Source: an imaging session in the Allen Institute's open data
# Three beats per flash: the visual cortex of a still mouse pulses at 4 Hz

A picture flashed every three quarters of a second might be expected to drive visual cortex once every three quarters of a second. In this mouse it did so mainly while she ran. When she sat still, the cortex beat up to three times per flash. One group of neurons peaked when the picture appeared, a second when it vanished, and a third, the largest, a third of a second into the blank screen. Between beats the whole imaged column often fell quiet.

This rhythm looks like idling, yet the mouse earned nearly all her rewards while sitting still. Running calmed the rhythm and sharpened the cortex's picture of the screen, but she then caught far fewer targets.

## The circuit and the experiment

Primary visual cortex receives the eyes' signals through the thalamus, mainly in layer 4, and works on them in the layers above and below. Its responses depend on what was just seen and on the animal's state.

Here 3,346 neurons were followed in a column 400 µm wide, at eight depths from 54 to 310 µm, each sampled about 11 times a second. The mouse, a seven-month-old female, made a fast calcium indicator (jGCaMP8s) concentrated in the cell bodies of excitatory and inhibitory neurons alike. The two kinds cannot be told apart here. "Activity" below means firing inferred from calcium.

She was in training on the Allen Institute's change-detection task. For an hour, one of eight photographs was flashed for 250 ms, with 500 ms of grey between flashes. After typically 14 flashes the photograph changed, and a prompt lick, a hit, earned water. Five minutes of blank screen came before and after, and a film ended the session.

Her performance was modest. She hit 87 of 273 changes (32%), licked on 3 of 39 sham changes (8%), and cut short 223 of 540 trials by licking too soon. In the last 17 minutes she almost gave up. She sat still for two thirds of the task and ran for about a sixth.

All measurements below come from this one session. Other work is cited, and guesses are marked.

## 1. The column falls quiet together, a quarter of a second apart

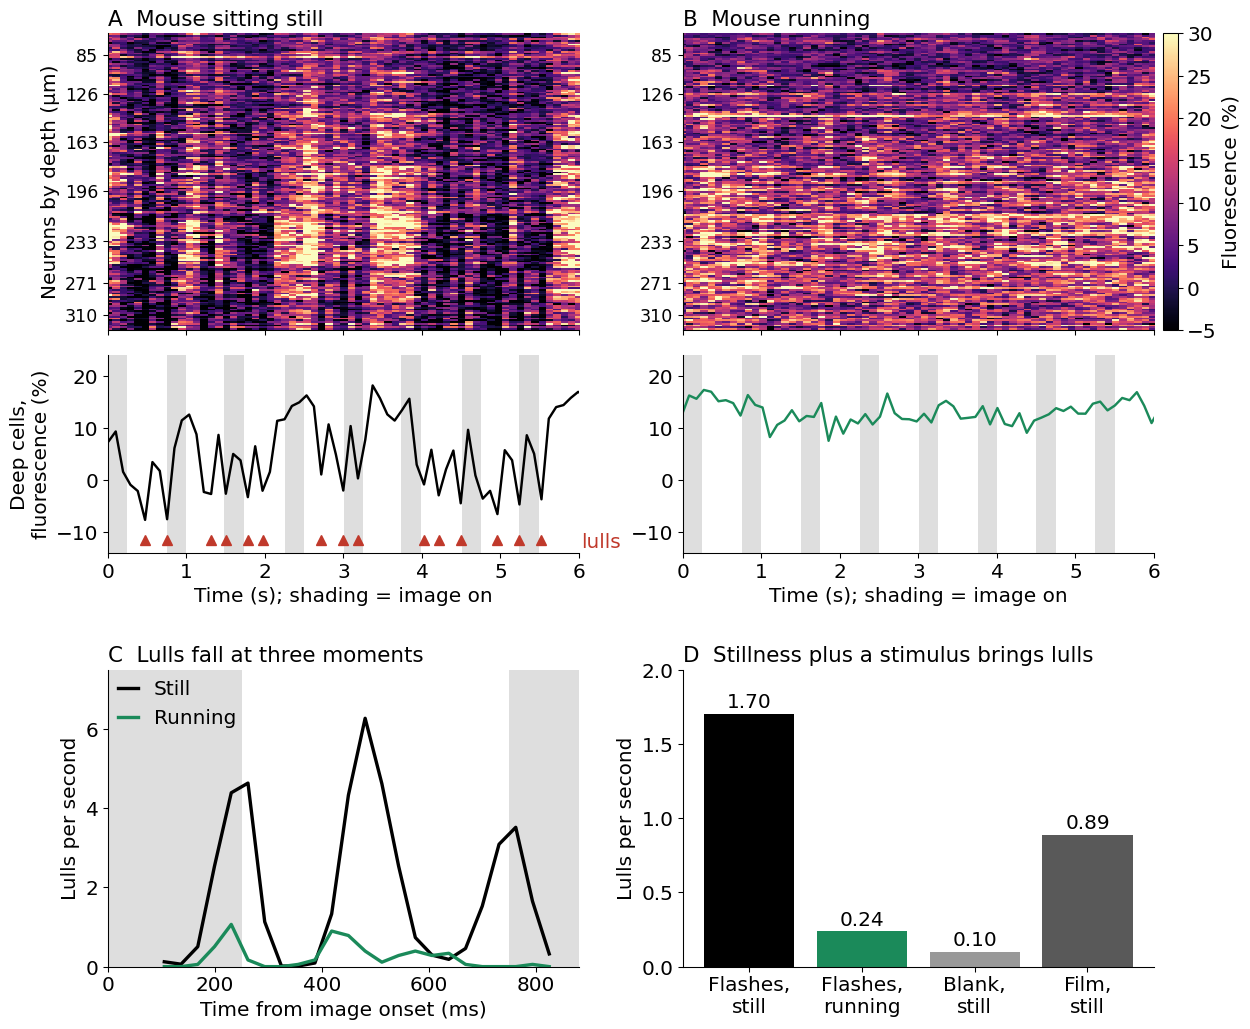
Panels A and B show six seconds of strong rhythm and six seconds of running. The dark vertical stripes are lulls: moments when the mean fluorescence of the deep cells drops by at least 6% of baseline and promptly recovers. A lull lasted roughly 130 ms. The upper cells fell quiet too, to 23% of their average activity.

In the still mouse, lulls clustered at about 240, 490 and 750 ms after a repeated image appeared (panel C), on 42%, 63% and 34% of flashes. That spacing amounts to 4 Hz. Most flashes had one or two of these lulls, and only 11% had all three. The middle lull was almost universal among neurons: 84% dipped significantly, and only 0.4% did the opposite. Movement of the brain should brighten some cells and dim others, so it is an unlikely cause. The average dip was also deeper in cell bodies (3.4% of their raw brightness) than in the surrounding tissue (2.4%).

Lulls came 1.70 times a second when the still mouse watched flashes, 0.24 times a second when she ran, and 0.10 times a second when she sat before a blank screen (panel D). The rhythm therefore depended on both stillness and a stimulus.

The image itself lasts 250 ms, so the first two lulls could simply follow its appearance and disappearance. The third cannot be explained so easily. It arrived after half a second of unchanging grey, before the next image could reach the cortex. It followed 47% of middle lulls but appeared on only 11% of flashes that lacked one. The film also provoked lulls, most often about 280 ms apart, and at different moments on each showing. The circuit thus seems to ring at a pace of its own, though the exact 4 Hz is probably set by the screen. On the one occasion that the flashes stopped, at the end of the task, the ringing died within about a second.

Electrical recordings have found visually evoked 3–5 Hz oscillations in mouse visual cortex (Einstein and colleagues, 2017). This is probably the same phenomenon, although there it was as likely in aroused mice as in calm ones. Its source is debated. One study ties it to the loop between thalamus and cortex (Nestvogel and McCormick, 2022). Another links a similar rhythm to familiar stimuli and strengthened connections within cortex (Gao, Lim and Chubykin, 2021). My guess is that the task's timing happens to lie near the circuit's natural period, so that each flash pushes it like a swing.

## 2. Different neurons lead each beat

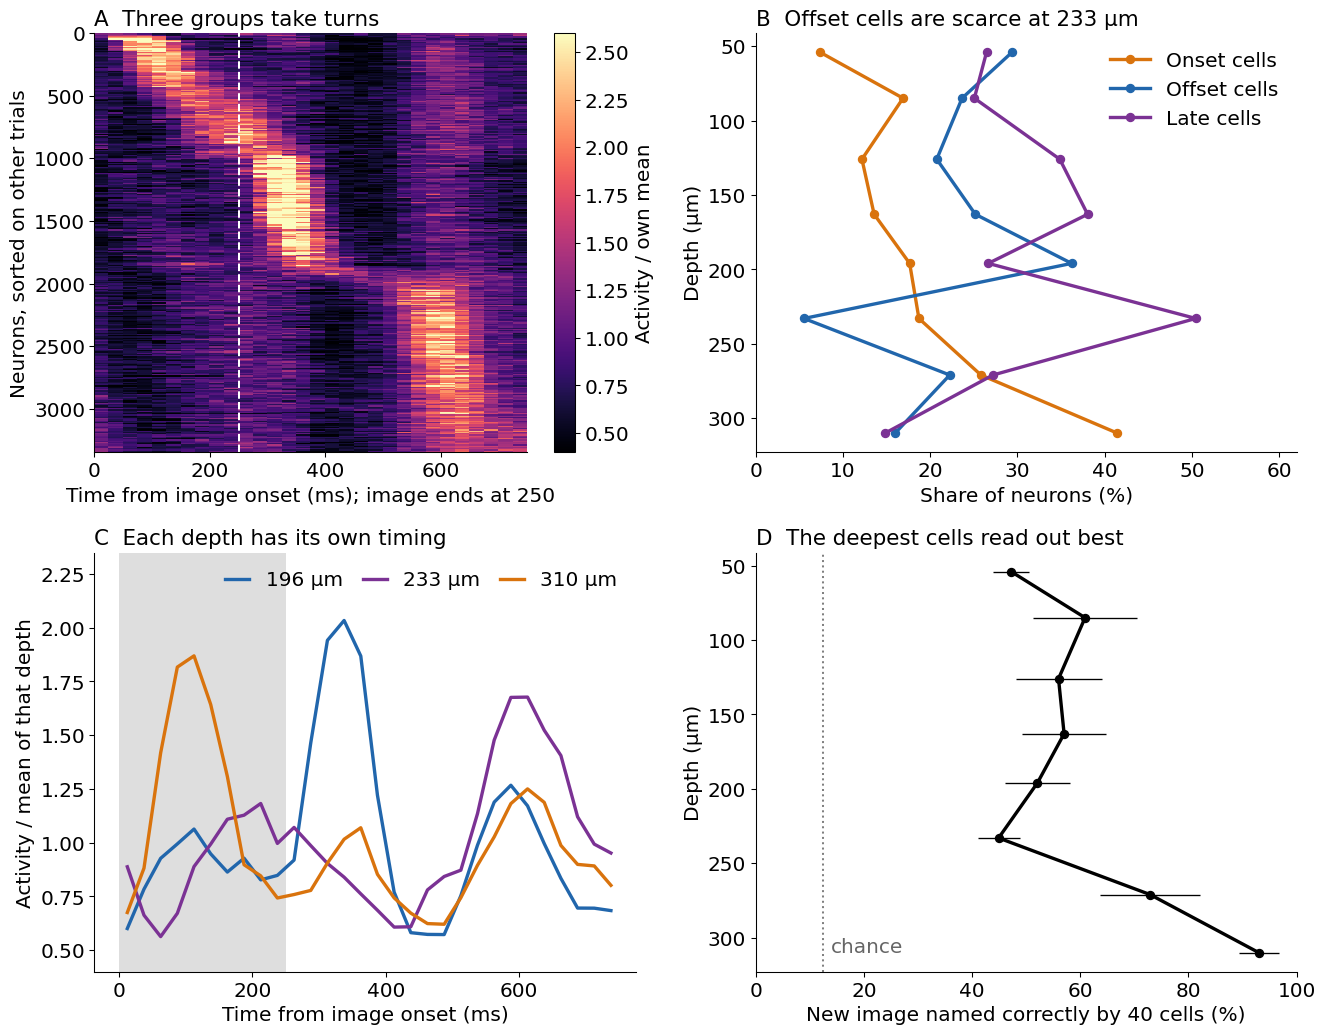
In the still mouse, most neurons had a favourite moment in the cycle (panel A). In all, 74% peaked in the same phase in two separate halves of the trials, against a little over a third by chance. Onset cells, 19% of all neurons, peaked about 140 ms after the image appeared. Offset cells, 22%, peaked at 340 ms, some 90 ms after it vanished. Late cells, 33%, peaked at 610 ms. Most neurons were thus most active when no picture was on the screen.

These are tendencies rather than fixed roles. Each group supplied only 36–55% of the activity in its own beat. When the mouse ran, the share of neurons peaking during the image rose from 27% to 61%, and included more than half of the late cells.

The offset beat carried its own description of the picture. During the image, 74% of neurons distinguished among the eight photographs, and at offset 66% did. Yet the two patterns of preference were almost unrelated, with a correlation of 0.07, although each pattern repeated across trials at about 0.8. A plausible reason is that removing a picture reverses every local change in brightness, and so excites different receptive fields.

Late cells were the busy cells of the resting cortex, twice as active as offset cells on a blank screen. Their beat looks like a rebound from the middle lull, but it did not need one. They peaked at 1.4 times their blank-screen activity after a lull, and at 1.6 times on flashes without one. My guess is that they surge when suppression by the image wears off, and that the lulls on either side trim this surge into a brief beat. It carried a weaker trace of the picture, some of which may be leftover calcium.

Averaged over the cycle, a repeating picture added little or no activity to the column of the still mouse. The mean lay between the blank-screen levels before and after the task. The picture mostly changed which neurons fired, and when.

## 3. Neurons 37 µm apart in depth keep different time

The three groups were unevenly stacked (panels B and C above). At 196 µm, 36% of neurons were offset cells. At 233 µm, only 6% were, and half were late cells. At 310 µm, onset cells led with 41%.

The step between 196 and 233 µm was the most surprising feature of the column. It held in all four quarters of the field, for all eight images, in both halves of the task, during running, and in uncorrected fluorescence. Cell bodies at these two depths were the same size, about 10.5 µm across.

Depth also set how much a neuron said about the picture (panel D). From a single flash of a new image, 40 random neurons at 310 µm identified it 93% of the time, where chance is 12.5%. Forty neurons at 271 µm reached 73%, and at shallower depths 45–61%. Even 350 neurons at 233 µm reached only 87%. The gap remained among cells with equally noisy signals.

My guess is that these thin sheets hold different cell types or receive different thalamic inputs. Their layers are uncertain. By depth alone, 310 µm would be near the top of layer 4. But the neurons there were larger (12.7 µm across) and sparser than those above, which looks more like the passage into layer 5.

## 4. A new image turns suppression into excitation

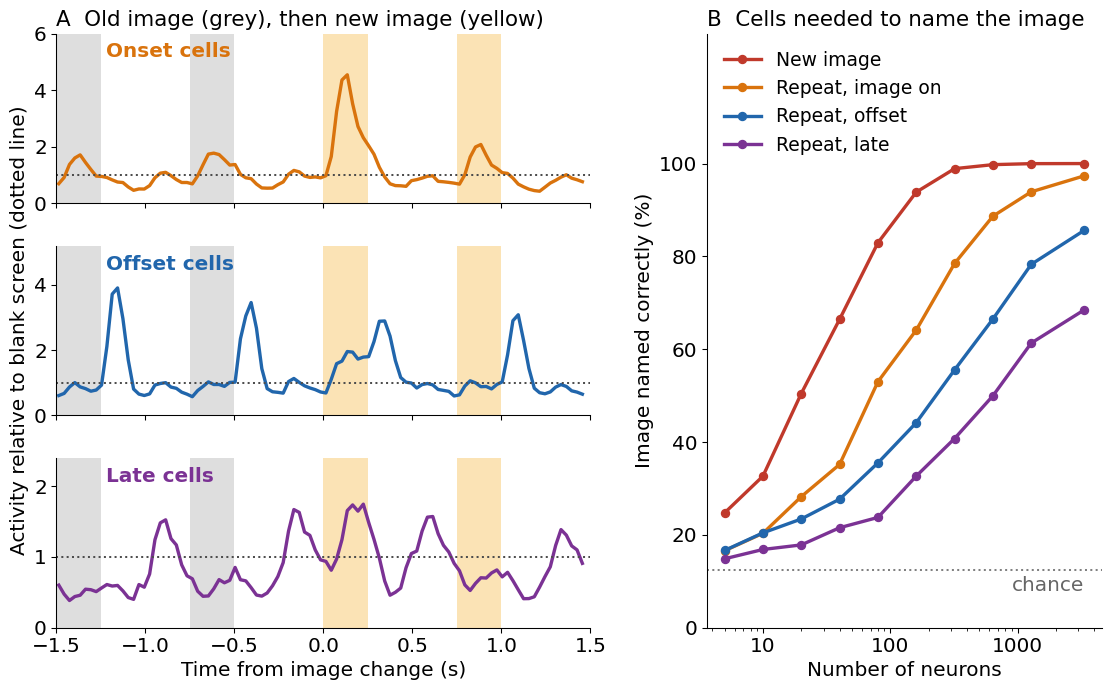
A change of image raised the column's activity during the flash 2.1-fold. The advantage lasted one flash. Neurons that preferred the new image fell to 40% of their first response on its second showing, and stayed at 36–42% through the ninth. Such adaptation is standard in this task, and models with depressing synapses reproduce it (Hu and colleagues, 2021).

The late cells did something less expected (panel A). A repeated image held them down to 0.60 of their blank-screen activity. A new image drove them up to 1.45, and to about 1.3 when the mouse neither licked nor moved the wheel. Blank-screen activity drifted upward by about half over the session, but the reversal held against both the early and the late level. The suppression needed stillness: while she ran, a repeated image no longer held these cells down. Late cells, a third of the population, supplied 37% of the extra activity at a change, and the less numerous onset cells 31%.

A likely mechanism is a shifting balance. Each image brings both excitation and broad inhibition. If repetition weakens the excitation more, the same picture will first drive these cells and then suppress them.

The adaptation was specific to the picture. A neuron's response to its favourite image was only 3% smaller, an insignificant amount, after an image that drove it well than after one that drove it poorly. Simple fatigue of the cell therefore explains little, which points to its inputs.

The old image did leave a mark. It could be identified from the response to the new one on 34% of changes, against 10% after shuffling, and hardly at all one flash later. That mark looked more like the old image's late beat than its onset response, so it may be lingering activity or lingering calcium.

## 5. Single neurons are unreliable, but a hundred or so suffice

The median neuron produced about five large calcium transients a minute, meaning peaks four times its noise (four to six, depending on how noise is gauged). These typically doubled its fluorescence and lasted a quarter of a second. About 7% of neurons produced one in a given repeat cycle, and 9% at a change. Even a change to its best image drew one from the median neuron only 20% of the time. Smaller events, probably including many single spikes, escape this count.

The load was uneven: the 5% of neurons most driven by a given new image carried 37% of the activity it evoked. Even so, 80 neurons drawn at random identified a new image 83% of the time, and 160 did so 94% of the time (panel B above). A repeated image needed four or more times as many neurons for the same accuracy.

Telling whether the image had changed was harder than naming it. From the first 220 ms of a flash, 160 neurons separated changes from repeats 79% of the time, and the whole population 90%. The overall strength of the response was one clue, but alone it levelled off at about 81%. The likely reason is that strength also swings with the rhythm and with running, and adding neurons cannot average away a fluctuation that they share. A change also altered which cells fired. With overall strength factored out, that pattern still let the whole population reach about 90%.

## 6. The cortex registers changes that the mouse ignores

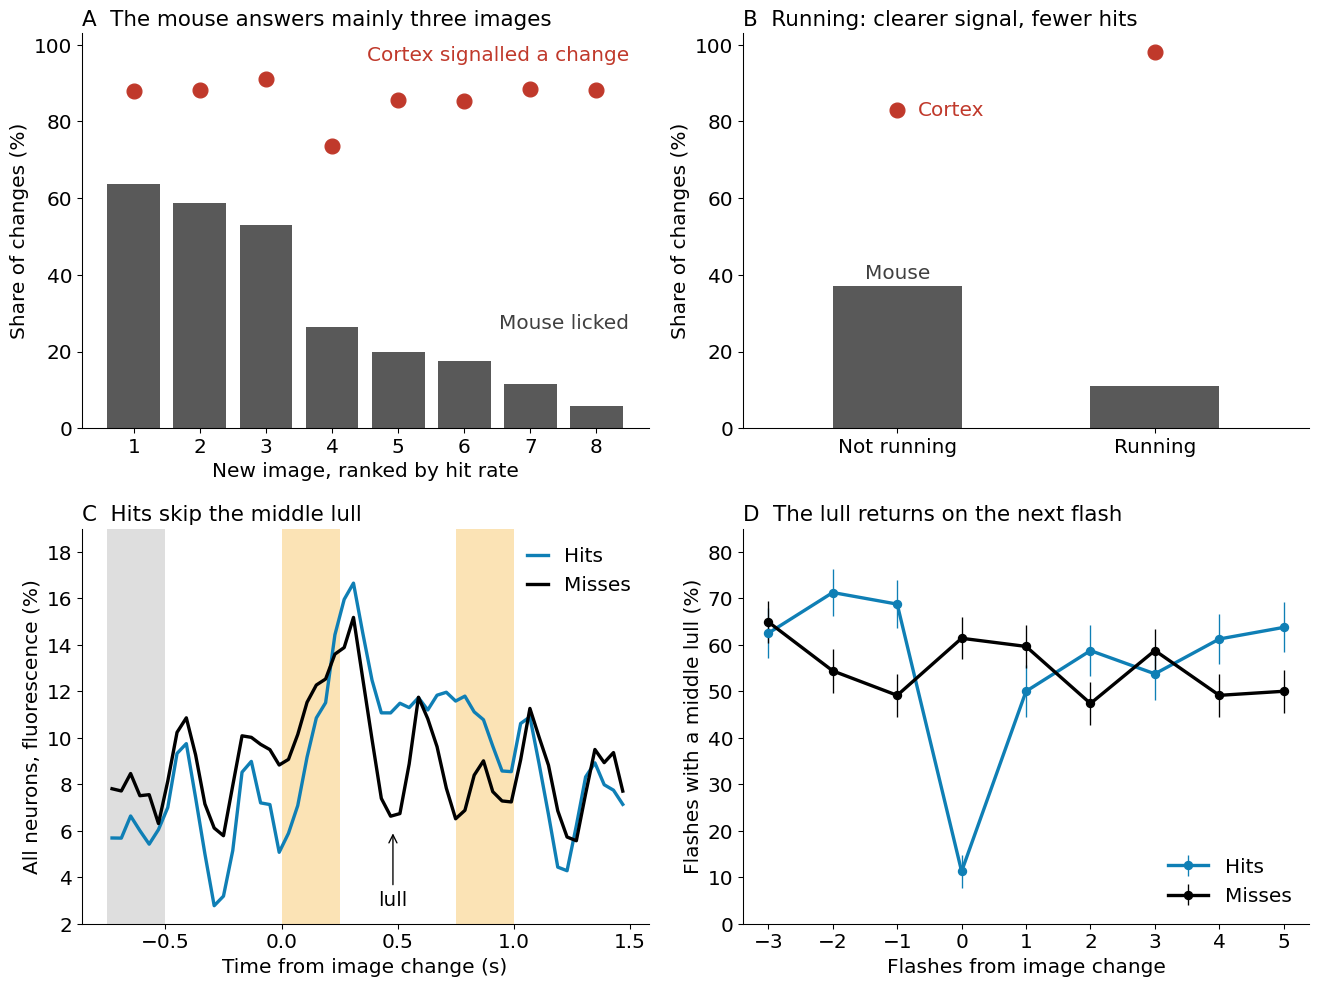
The mouse answered mainly three pictures (panel A). She hit 58% of changes to her best three and 16% of changes to the other five, with single images ranging from 6% to 64%. The picture being replaced made no detectable difference.

The column did not share her bias. A readout trained on its early activity flagged 89% of changes to the three favoured images and 84% of changes to the others, while wrongly flagging 6% of repeats. Across the eight images, the size of the early response showed no relation to her hit rate (correlation 0.04). The population identified the new image on every hit and every miss. It flagged a change on 83% of misses, somewhat fewer than the 93% of hits.

Running widened the gap (panel B). It raised the response to a repeated image by 55%, and 80 neurons then identified that image 64% of the time instead of 40%. Better coding during running is well known (Christensen and Pillow, 2022). The effect varied with depth: over the whole cycle, activity fell by 34% at 85 µm and rose by 48% at 310 µm.

The cortex flagged 53 of the 54 changes that came during running. About half of that gain reflects a general boost, since running also doubled the wrongly flagged repeats, from 5% to 10%. The mouse hit six of those changes, or 11%, against 37% otherwise. Her late loss of interest does not explain this, since the figures for the first 43 minutes were 17% and 50%.

Her main limit therefore seems to lie in using the signal. Perhaps, at this stage of learning, downstream circuits have linked licking more firmly to some pictures than to others. She did lick at 7% of repeats of the favoured pictures and 5% of the others, but that difference could be chance. She may also rely on parts of the screen that this small column does not see.

## 7. Acting interrupts the rhythm for one flash

Two of the lulls obeyed different rules. A new image all but removed the first lull, whether or not the mouse responded. The middle lull tracked what she did (panels C and D above). With the mouse still beforehand, it appeared on 61% of misses, as on ordinary repeats, but on only 11% of hits. Misses start from a higher level in panel C partly because they came later in the session. Activity on hits ran about 20% above that on misses at 100–200 ms. The two parted clearly at 200–300 ms, ahead of the typical lick at 460 ms but about when the wheel began to move.

Reward was not required, because mistaken licks at repeated images also cut the middle lull, to 25%. Licking was not required either: of 19 misses on which she merely moved the wheel, only one had the lull. Nor was licking enough. One flash after a hit the lull was back on 50% of trials, while the mouse was still drinking. The start of an action seems to be what matters. Across 29 runs, the middle lull still appeared on 45% of the last flashes before the wheel moved, then on 17% and 3% of the next two. A brief arousal signal, perhaps acetylcholine or noradrenaline, could do this. That is a guess, and pupil size was not available to test it.

Mistaken licks had an earlier sign as well. On 88 repeats that the mouse went on to answer, activity in the first 220 ms was 58% higher than usual, with the wheel still motionless. It is tempting to say that the cortex mistook a repeat for a change. But a similar rise, 47%, came before 29 twitches of the wheel with no lick, so it may mark any impending movement.

Finally, the rhythm showed no sign of harming detection. The flash before a hit had a middle lull more often than the flash before a miss, 69% against 49%. The link between rhythm and success was only marginal once fidgeting, image and time in the session were allowed for. Middle lulls were also about as common while she worked (62% of still repeats) as after she had nearly quit (65%). In this mouse, a column that fell quiet nearly twice a second was the ordinary condition in which she waited for a change and caught it.

